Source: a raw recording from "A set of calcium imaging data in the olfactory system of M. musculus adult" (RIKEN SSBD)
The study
In vivo two-photon GCaMP imaging of sensory neuron cell bodies, their axon terminals in olfactory bulb glomeruli, and mitral/tufted cells, comparing activity during nasal airflow and during odors at several dilutions.

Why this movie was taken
It is one trial of many in the collection, not chosen for what it shows, and may be uneventful. It films mitral/tufted cells (dendrites in glomeruli, inferred) expressing GCaMP3 (brighter when calcium rises) in a living, tracheotomized mouse. Odor: guaiacol 1:1000 (inferred from the file label), for 12 s; onset near 55 s is inferred, not recorded. Artificial sniffing, one cycle per 0.6 s (inferred). Both panels show the same 326 x 24 µm strip, 0.66 µm per pixel, enlarged 3x. Top: fluorescence, fixed contrast, lightly smoothed. Bottom: dF/F against the 48-53 s mean, 4 µm blur, detector offset not subtracted; black no change, red +30%, yellow +80%, white +150% or more, blue -25%, cyan -50%. Frames are 0.094 s apart, each the mean of 3 scans, covering 48.0-75.9 s of an 81 s recording. No motion or bleaching correction. No structures are labelled.

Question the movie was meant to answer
Does fluorescence in the strip change around the odor period or with the sniff cycle, and if so where, when and in which direction?

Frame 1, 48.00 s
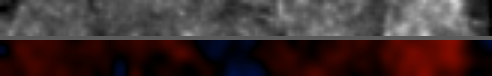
Mitral and tufted cells, the output neurons of the olfactory bulb, are being filmed here, probably at their dendritic tufts in a row of glomeruli. In each glomerulus, sensory axons carrying one type of odorant receptor release glutamate onto these tufts. Depolarization then lets calcium in through NMDA receptors and voltage-gated channels, and GCaMP3 brightens. Local interneurons restrain the tufts, so the same input can excite one glomerulus while others are inhibited. In other work, nasal airflow alone imposes a breathing-locked rhythm on the bulb, attributed mainly to the mechanical sensitivity of sensory neurons (PMC8007577), so artificial sniffing may impose a rhythm before any odor arrives. Guaiacol, expected near 55 s, will test whether odor adds to, reshapes or suppresses that activity.

At this moment, before odor, the tufts are not uniformly at rest. The brightest compartment, about 50-55 µm wide and sharply bounded as a glomerulus would be, sits roughly 13-17% above its own 48-53 s mean. The far end is raised by about 5%, other neuropil less, and a patch near the middle lies slightly below its mean. The bright glomerulus may therefore be caught near the calcium peak of a sniff, though spontaneous firing or slight tissue movement could look the same in one frame. Its higher fluorescence could also reflect more GCaMP3 or denser dendrites.

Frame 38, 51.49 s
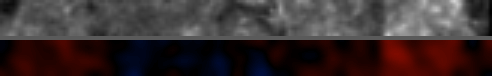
Without odor, the tufts already follow the artificial sniff. GCaMP3 in the brightest glomerulus and in the far-end glomerulus, about 60 µm wide, rises and falls together every 0.60 s, typically by 7-8% either side of the local mean, with no measurable lag between them. The dimmer region next to the brightest glomerulus oscillates in the same phase at about half that size, and the rest of the tissue more weakly still. One inhalation-paced input, probably airflow acting on sensory neurons, therefore reaches several glomeruli at once.

The brightest glomerulus adds a slower change of its own: its sniff peaks shrink to 0-4% around 49-50.3 s and then grow to about 13% by 51.58 s, while the far end keeps a steady 5-9%. Changing sensory input or local inhibition in that glomerulus could modulate its response from sniff to sniff. Lateral tissue movement stays below 0.2 µm here, so it is an unlikely source, though a sniff-locked focus change cannot be excluded. An odor response must exceed this paced, fluctuating baseline.

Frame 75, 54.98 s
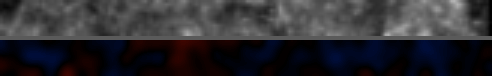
Before odor can act, the brightest glomerulus passes through a few stronger sniff responses and then quiets. Its peaks reach about 12-17% above the mean at 51.58, 52.05 and 52.80 s, then shrink to 9% at 53.37 s and to about 0-2% by 53.9-54.5 s, with troughs of 9-12% below the mean from 54.2 s on. The rhythm never stops; its whole level rises and falls across the glomerulus and respects its border. Slowly changing sensory drive or local inhibition shared by its sister tufts probably sets how strongly each inhalation is passed on.

The far-end glomerulus keeps cycling between about 9% above and 6-9% below its mean throughout, in step with the brightest one, so a strip-wide brightness change cannot explain the slower wave. Both remain locked to the 0.6 s sniff. No response beyond this range is visible by 54.98 s, so guaiacol has not yet visibly excited these tufts.

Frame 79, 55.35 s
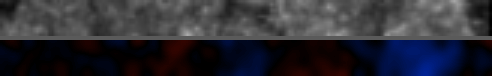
The tufts at both ends pass through the falling part of one ordinary sniff cycle together, so a shared inhalation-paced drive still describes them best. The far-end glomerulus peaks at about 10% above its mean at 55.16 s and is back at its mean by 55.35 s. The brightest glomerulus peaks at 2-3% within one frame of that and falls to about 9-10% below its mean by 55.35 s, across its full width. Its lower level comes from the slow decline already under way; the size of the swing is similar in both.

Glutamate release and firing probably ease between inhalations while calcium is cleared. A trough this deep in the brightest glomerulus has occurred several times before odor, so it needs no guaiacol-evoked suppression to explain it. The tissue between the ends changes little. Guaiacol is due at about this time, but none of these tufts has yet left its pre-odor range.

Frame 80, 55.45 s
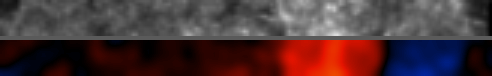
The mitral/tufted tufts of a previously quiet glomerulus, next to the brightest one, have just fired together. Across about 65-70 µm, GCaMP3 rises from near its mean to roughly 25% above it, and 35-40% near the centre, within one 0.094 s frame, exceeding the pre-odor swings of every glomerulus in the strip. The response marks this region out as a separate glomerulus.

A rise this quick, filling the compartment and stopping at its border, suggests a synchronized burst: axons sharing one receptor release glutamate, and sister cells may reinforce one another. Its timing, about 0.4 s after the inferred onset, fits guaiacol arriving, though one frame cannot exclude a strong airflow-driven burst.

The adjacent glomerulus stays about 10% below its mean, so strip-wide brightening is unlikely. That dip is a sniff trough that began before the burst, so inhibition from this glomerulus probably did not start it. Tissue on the other side rises only slightly.

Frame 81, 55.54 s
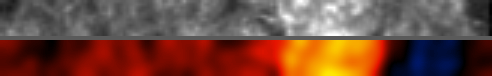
The mitral/tufted tufts of the newly active glomerulus are loading with calcium even faster. GCaMP3 climbs from about 27% to 60% above its mean within one more frame, reaching 70-75% at the centre, so this glomerulus now outshines its normally brighter neighbour. The step is larger than the last. Sensory glutamate input and spiking are probably still building, although GCaMP3's lag could prolong the rise after calcium entry slows.

Tissue on the other side now joins in, so its small earlier rise was a beginning. Much of it reaches 10-20%, and about 20 µm beside the active glomerulus approaches 25%. That fringe is wider than the display blur; it could be weaker excitation of other dendrites or out-of-focus light from the active tufts.

The previously dipping glomerulus recovers only to about 5% below its mean. A shared inhalation drive could underlie the broad rise, with guaiacol adding the strong local response, but later sniffs must separate these.

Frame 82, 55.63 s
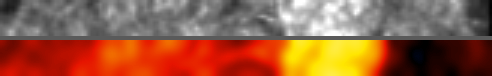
Excitation is spreading to more mitral/tufted tufts, and the glomeruli are on different time courses. In the first responder, calcium is still rising but more slowly, with GCaMP3 going from roughly 60-75% to 75-90% above its mean. Net calcium entry is probably easing, though GCaMP3's own lag blurs this. The tissue beyond it, including part of the far end, speeds up instead, from about 10-20% to mostly 20-35%. Its strongest patches, near 40-45%, lie some 65-120 µm from the active border. Stray light from the first responder, which I offered for the nearer fringe, cannot easily explain that; these dendrites probably receive their own input.

In other work, glomeruli differ in response latency within a sniff, according to how strongly their receptors are driven. That would fit a strong early responder followed by weaker, later ones here. The previously dipping glomerulus only returns to about its mean, so the drive is selective. Guaiacol remains the likely cause, but repetition must confirm it.

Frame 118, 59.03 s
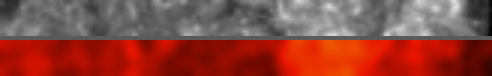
Guaiacol now looks like the probable cause, because the first responder's mitral/tufted tufts fire again with every sniff, far above their pre-odor range. GCaMP3 there crests at about 80% at 55.72 s and 95% at 56.20 s, then at 79%, 71%, 65% and 67% on the next four sniffs, falling between them to 35-60%. Each inhalation probably renews glutamate release before calcium has cleared, so bursts ride on a raised floor. In other work, reduced glomerular responses after a long odor pulse reflect mainly adaptation of the sensory neurons (PMC4585128), which could explain the shrinking peaks; local inhibition may add to it.

A patch about 60-80 µm wide beyond the middle tissue follows its own course: it is strongest on the second and third sniffs, about 73% at 56.38 and 56.85 s, then drops to 35-50%. It peaks about 0.1 s later in each sniff than the first responder, so separate input is likelier than stray light. The tissue between them rises in time with the first responder and may partly carry its scattered light.

The glomerulus that had dipped also joins, reaching 37% at 56.38 s and 46% at 58.27 s. This exceeds its pre-odor peaks of 17%, so odor probably excites it too, and lasting suppression is unlikely.

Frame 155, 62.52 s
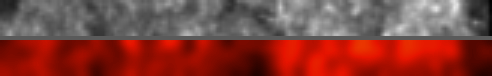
The first responder's mitral/tufted tufts keep bursting once per sniff, and the bursts have almost stopped shrinking. GCaMP3 there crests at about 63% at 59.21 s and 55% at 62.22 s, and falls to 26-30% between bursts, to 22-28% at the end. The floor never reaches the pre-odor mean because each new inhalation arrives before calcium has cleared. The slow decline fits sensory neurons approaching a steady, partly adapted response to sustained guaiacol.

The second responsive patch is less regular. Most of its sniff peaks lie near 28-38%, but the one at 61.19 s reaches about 42%, with a spot above 50%, before the patch returns to its usual size. The first responder shows no matching surge, so this patch probably varies in its own input or excitability from sniff to sniff.

The usually brightest glomerulus peaks at 30-41% through 61.2 s, weakens to about 17% at 61.95 s and recovers to 25%. Its sniff peaks remain mostly above the pre-odor range, so odor-evoked excitation there is plausible, while the slower waxing and waning resembles what it did before odor.

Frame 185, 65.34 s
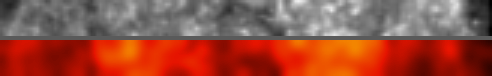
The first responder's mitral/tufted tufts repeat nearly identical bursts, one per sniff. GCaMP3 crests at 52%, 53%, 50%, 50% and 48% between 62.9 and 65.3 s, falling each time to about 21-24%. Each inhalation probably renews guaiacol-driven glutamate release, calcium is partly cleared before the next, and adaptation has slowed to a percent or two per sniff.

The second responsive patch declines over the same sniffs, from about 28% to 17-20%, then surges to about 36% at 65.33 s while the first responder does not. Its outer border toward the far end stays sharp, and it peaks slightly later in the cycle, which supports a second odor-responsive glomerulus with its own variable input.

The usually brightest glomerulus swings between about 10-19% and 23-32% every sniff, trailing the first responder by nearly 0.2 s. Before odor the two rose together, so guaiacol has probably changed when in the sniff their tufts are driven. A uniform brightness change could not produce this offset.

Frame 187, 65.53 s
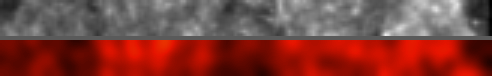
The first responder's mitral/tufted tufts lose much of their calcium signal within a third of a sniff, the falling half of an ordinary burst. GCaMP3 drops from about 44% to 23% above its mean in 0.19 s, across most of the glomerulus. The second responsive patch dims from about 36% to 24%, and the far end also weakens. Probably glutamate release and spiking lapse between inhalations while calcium is cleared, with interneuron inhibition possibly hastening the fall. Such a drop is within reach of GCaMP3, whose fluorescence decays over roughly 0.2 s in beating heart cells (PMC4630588).

Over the same interval, the usually brightest glomerulus climbs slightly, from about 21% to 25%, so its tufts are now driven later in the sniff. Glomeruli activated by one odor can differ in onset latency and duration (PMC8059884). A breathing-related focus change could add to such opposing steps, although lateral movement is negligible. Guaiacol-evoked excitation has not ended: both responders remain above their pre-odor mean.

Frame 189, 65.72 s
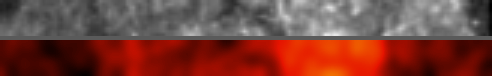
The first responder's mitral/tufted tufts fire together again, refilling with calcium at the next inhalation. GCaMP3 there sinks to roughly 20% above its mean at 65.63 s, then jumps to about 35-42% one frame later, across the whole glomerulus and up to its border. A quick rise after a trough is what repeated guaiacol-driven bursts should look like. Sensory axons probably release a fresh volley of glutamate, and sister cells may synchronize.

The usually brightest glomerulus dims instead, from about 25% to 14%, because its tufts run later in the sniff and are still in their falling phase. Its fall starts before its neighbour rises, so inhibition from that neighbour's new burst is unlikely to start it. A focus shift may still contribute. The second responsive patch fades to 15-20% and has not joined; in the first burst it also lagged.

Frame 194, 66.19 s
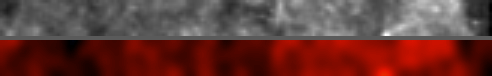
The mitral/tufted tufts complete one sniff-driven calcium cycle, with the glomeruli peaking in sequence. In the first responder, GCaMP3 crests at about 40-50% above its mean at 65.81-65.91 s, then falls to just under 20% by 66.19 s. Trough to near-trough takes roughly 0.56 s, close to the 0.6 s sniff, which supports inhalation-locked guaiacol input. The burst is about half the size of the first ones, as adaptation and inhibition would produce.

The second responsive patch does join, weakly and late, reaching 25% at 65.91 s, so its absence in my last note was a delay. The usually brightest glomerulus follows, rising from about 14% to 30% at 66.00 s. Differences in receptor drive or local inhibition probably set these lags.

By 66.19 s all are dimming together, which a simple focus seesaw would not predict.

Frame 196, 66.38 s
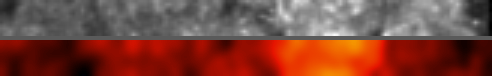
The first responder's mitral/tufted tufts fire their next burst on schedule, another evenly spaced cycle in the odor period. GCaMP3 there climbs from just under 20% to about 30% above its mean at 66.29 s and 40-50% by 66.38 s, across the glomerulus and up to its border. This upstroke starts about 0.57 s after the last one, within one frame of the 0.6 s sniff, which strengthens the case for inhalation-timed glutamate release from guaiacol-driven axons. The burst is about as large as the previous one, so adaptation has largely settled.

The usually brightest glomerulus sinks again meanwhile, from about 20% to 14%. Its decline began before this burst, as in the last cycle, so a later position in the sniff explains it better than inhibition from its neighbour's new burst. The two rose together before odor, so the offset is probably imposed by guaiacol rather than fixed. The second responsive patch brightens from 11% to 18%, consistent with its usual lag.

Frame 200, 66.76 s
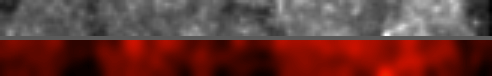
The mitral/tufted tufts repeat the same firing sequence for a second sniff, so each glomerulus holds its own place in the cycle. The first responder's GCaMP3 crests at about 47% above its mean by 66.47 s, then falls to roughly 20% by 66.76 s, about 0.57 s after its last near-trough. The second responsive patch peaks next, near 24% at 66.57 s. The usually brightest glomerulus reaches about 25% at 66.57-66.66 s, and by 66.76 s all are fading, as they did last cycle.

The brightest glomerulus trails the first responder by roughly 0.1-0.2 s, a quarter to a third of a sniff. Strong guaiacol input may bring the first responder's tufts to threshold earlier than airflow did, while weaker drive or odor-recruited inhibition may delay the brightest one. Glutamate imaging elsewhere shows that onset latency and duration already differ in the sensory input to each glomerulus (PMC8059884), so inhibition is not required.

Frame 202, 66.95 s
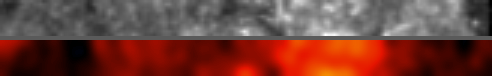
The first responder's mitral/tufted tufts fire another burst on the same schedule, so rhythmic input is still reaching them near the inferred end of the odor, about 67 s. GCaMP3 there edges from roughly 19% to 21% above its mean at 66.85 s, then jumps to about 35-42% by 66.95 s, filling the glomerulus to its borders. This upstroke comes about 0.57 s after the last and is only slightly smaller, as expected if each inhalation brings guaiacol to already adapted sensory axons.

A spot about 10-15 µm wide, some 20 µm outside the border, rises alongside, from near 5% to 30-35%. It may be a dendrite of a cell sharing this input, though scattered light or focus could contribute.

The usually brightest glomerulus again fades first, to about 11%, while the second responsive patch has barely begun to rise, keeping its lag. If guaiacol drives these bursts, they should weaken over the coming sniffs; airflow-paced bursts would continue.

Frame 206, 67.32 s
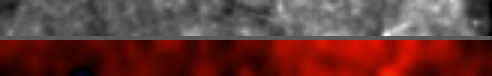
The mitral/tufted tufts complete another full sniff cycle in the same order, so guaiacol removal, expected near 67 s, has not yet visibly changed their firing. In the first responder, GCaMP3 crests at about 44% above its mean at 67.04 s, then falls to 21% by 67.32 s, about 0.56 s after the last near-trough. This burst was already rising before the inferred offset, and residual odor could clear slowly, so the next sniffs are the real test.

The spot outside the border peaks and fades with the first responder, supporting a shared input. The second responsive patch reaches only about 20%, slightly below its recent peaks, perhaps through adaptation.

The usually brightest glomerulus again trails, cresting near 24% at 67.13-67.23 s. Its side facing the first responder reaches about 30%, the opposite side 19%, so its tufts may not be driven uniformly, although scattered light from the first responder could raise the near side.

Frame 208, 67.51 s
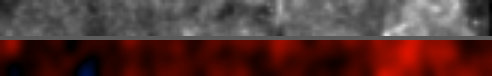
The first responder's mitral/tufted tufts miss the burst due now, the first sign that guaiacol drive is being withdrawn. Recent upstrokes, about 0.6 s apart, predict renewed brightening by about 67.51 s. Instead GCaMP3 keeps falling, from 21% to 14% at 67.42 s and 8% at 67.51 s, below every earlier trough of the odor period. It falls smoothly, as expected if calcium is cleared with no fresh entry. Probably this inhalation carries little odor, so sensory axons release less glutamate. A delayed or skipped sniff could look the same, so the next few frames matter. The second responsive patch also fades to about 7%, and the tissue beside the first responder loses its rise too, so whatever it carries stops together.

The usually brightest glomerulus still passes through a trough, but a shallow one: it dips to about 17% at 67.42 s, against 10-15% in recent cycles, and turns upward to 19%. Its rhythm therefore does not depend on its neighbour's burst, while its higher floor hints at extra excitation or lifted inhibition. The far end is in an ordinary trough at about 4%, so the sniff itself has not visibly failed.

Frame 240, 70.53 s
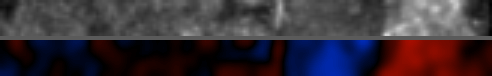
The first responder's mitral/tufted tufts fall silent after the inferred guaiacol offset and sink below their starting activity, while neighbouring glomeruli keep following the sniff. Its GCaMP3 crosses the mean near 67.9 s, lies about 4% below it by 67.98 s and 7-10% below from 68.6 to 70.53 s, deepest in the centre at about 15%. No burst interrupts the fall, and even the small airflow rhythm it had before odor shrinks to about a third. Airflow-paced input has therefore probably weakened there. In other work, suppressed mitral/tufted calcium nearly always comes with reduced glutamate input (PMC8059884), which favours adapted receptor axons over interneuron inhibition, though neither is seen here.

The far end still cycles by about 13-16% per sniff, so sniffing has not stopped. The brightest glomerulus rebounds: its sniff peaks reach 36% at 67.88 s and 42% at 68.35 s, above the level just before offset, then ease to about 30%. Release from odor-driven inhibition or its own odor-off excitation could explain this.

A thin process along the first responder's border brightens as the tufts go dark, strongest near 68.6 s, and fades by about 70.5 s. It responds to odor removal and shows no sniff rhythm, so it may belong to a different neuron; cells beside glomeruli can respond to odor offset (PMC3578271). The second responsive patch is within 2-5% of its mean.

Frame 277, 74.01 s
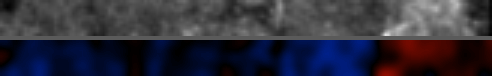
The first responder's mitral/tufted tufts stay depressed about 7 s after the inferred guaiacol offset, with no recovery. GCaMP3 there holds 6-11% below its mean in every phase of the sniff, with only a ripple of about 1%. The second patch and the middle tissue sit within about 2% of their means for most of this time, so bleaching or a strip-wide drift is an unlikely cause. Adapted sensory axons could still withhold the tonic input, and lingering inhibition could contribute.

The far-end and brightest glomeruli go on following the sniff. The far end's peaks shrink from about 14% to 6% and its troughs deepen from about 1% to -6%, so its raised average relaxes toward the pre-odor level. The brightest glomerulus swings between 36% and 16% at first and between 16% and about 5% by 73.5-74.0 s, with a temporary surge to 29% near 72.49 s. Its rebound after odor is therefore wearing off over several seconds, although its peaks exceed its pre-odor range until about 72.7 s. The thin process at the first responder's border has returned to its starting level.

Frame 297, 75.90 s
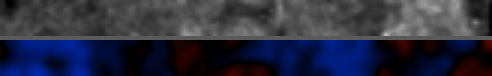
With guaiacol presumably gone, the mitral/tufted tufts of the far-end glomerulus still follow the sniff. GCaMP3 there alternates between 1-2% above its mean (74.28, 74.94 and 75.60 s) and about 9-10% below (74.66, 75.22 and 75.90 s), close to one cycle per 0.6 s. Its average has slipped about 4% below the pre-odor level. The brightest glomerulus peaks within about 0.1 s of it, from 14% down to 6-7% above its mean, falling to about its mean between sniffs. Airflow-driven sensory input, perhaps partly mechanical, probably paces both, as it did before odor, although sniff-locked focus changes could add to these small swings.

The first responder's tufts barely join: they stay 7-12% below their mean, with a ripple of about 1% against 3-4% before odor. Its strong bursts therefore probably needed guaiacol timed by inhalation, and adapted axons or lingering inhibition may still hold it down. The middle tissue and second patch remain within about 3% of their means, so bleaching can account for little of this.

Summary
Mitral and tufted cells collect glutamate from sensory axons in glomeruli, each serving one receptor type, and GCaMP3 reports the calcium that enters as they depolarize. Local interneurons probably shape this output. Before odor (48-55 s), the tufts already followed the artificial sniff: the far-end and brightest glomeruli swung together by about 7-8% either side of their means every 0.60 s, and the future first responder by 3-4%. At 55.45 s the first responder fired abruptly, reaching about 60% above its mean by 55.54 s and 95% at 56.20 s. It then burst once per sniff, 20 times in all, with peaks shrinking to about 44% by 67.03 s, probably through sensory adaptation and inhibition. A patch beyond it peaked later in each sniff, strongest at 56.4-56.9 s (73%). The burst due near 67.5 s failed. The first responder then sank about 7-12% below its mean and stayed there, while the brightest glomerulus rebounded to 42% at 68.35 s and relaxed over several seconds. It and the far end kept swinging with the sniff through 75.90 s.

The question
Yes. Fluorescence changes both with the sniff rhythm and around the odor period. The 0.60 s rhythm runs throughout, in step across glomeruli before odor. Around the odor, the first responder rises from 55.45 s, bursts every sniff, and falls below its mean from about 67.9 s (compare 55.54, 66.95 and 75.90 s). The second patch rises less and about 0.1 s later per sniff; the far end also rises, to 46%. The brightest glomerulus rises from the second odor sniff, to 46% at 58.27 s, and again after offset. Three other trials in the same field repeat the onset, the bursts, the undershoot and the rebound, so chance fluctuation is unlikely. Lateral drift stays under 1 µm and bleaching is small. Odor and sniff times were not recorded and no blank-air trial was checked, so guaiacol as cause is an inference, and sniff-locked focus change cannot be excluded.

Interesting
1. The first responder stays 7-12% below its mean for about 8 s after odor, and its airflow rhythm shrinks to about a third. The drop recurs in all four trials and the baseline recovers between them, so I am confident of it. Adapted axons withholding tonic input is my preferred cause, with moderate confidence. Imaging axon terminals alongside tufts would separate input loss from inhibition.

2. Odor shifts sniff timing. The first responder, far-end and brightest glomeruli peak together before odor; during it the first responder advances by roughly 0.1 s and the brightest is delayed by up to 0.1 s, so they separate by 0.15-0.2 s. The other trials repeat this. I am confident of the shift, not of its cause: stronger drive may advance one, and weaker drive or inhibition may delay the other. Recorded sniffs and locally blocked GABA receptors would test it.

3. A thin process along the first responder's border brightens as the tufts go dark, peaks near 68.6 s and fades within about 3 s, in all four trials. It may belong to a neuron excited or disinhibited by odor removal. I am confident of the event, not of the cell's identity; single-cell filling could trace it.

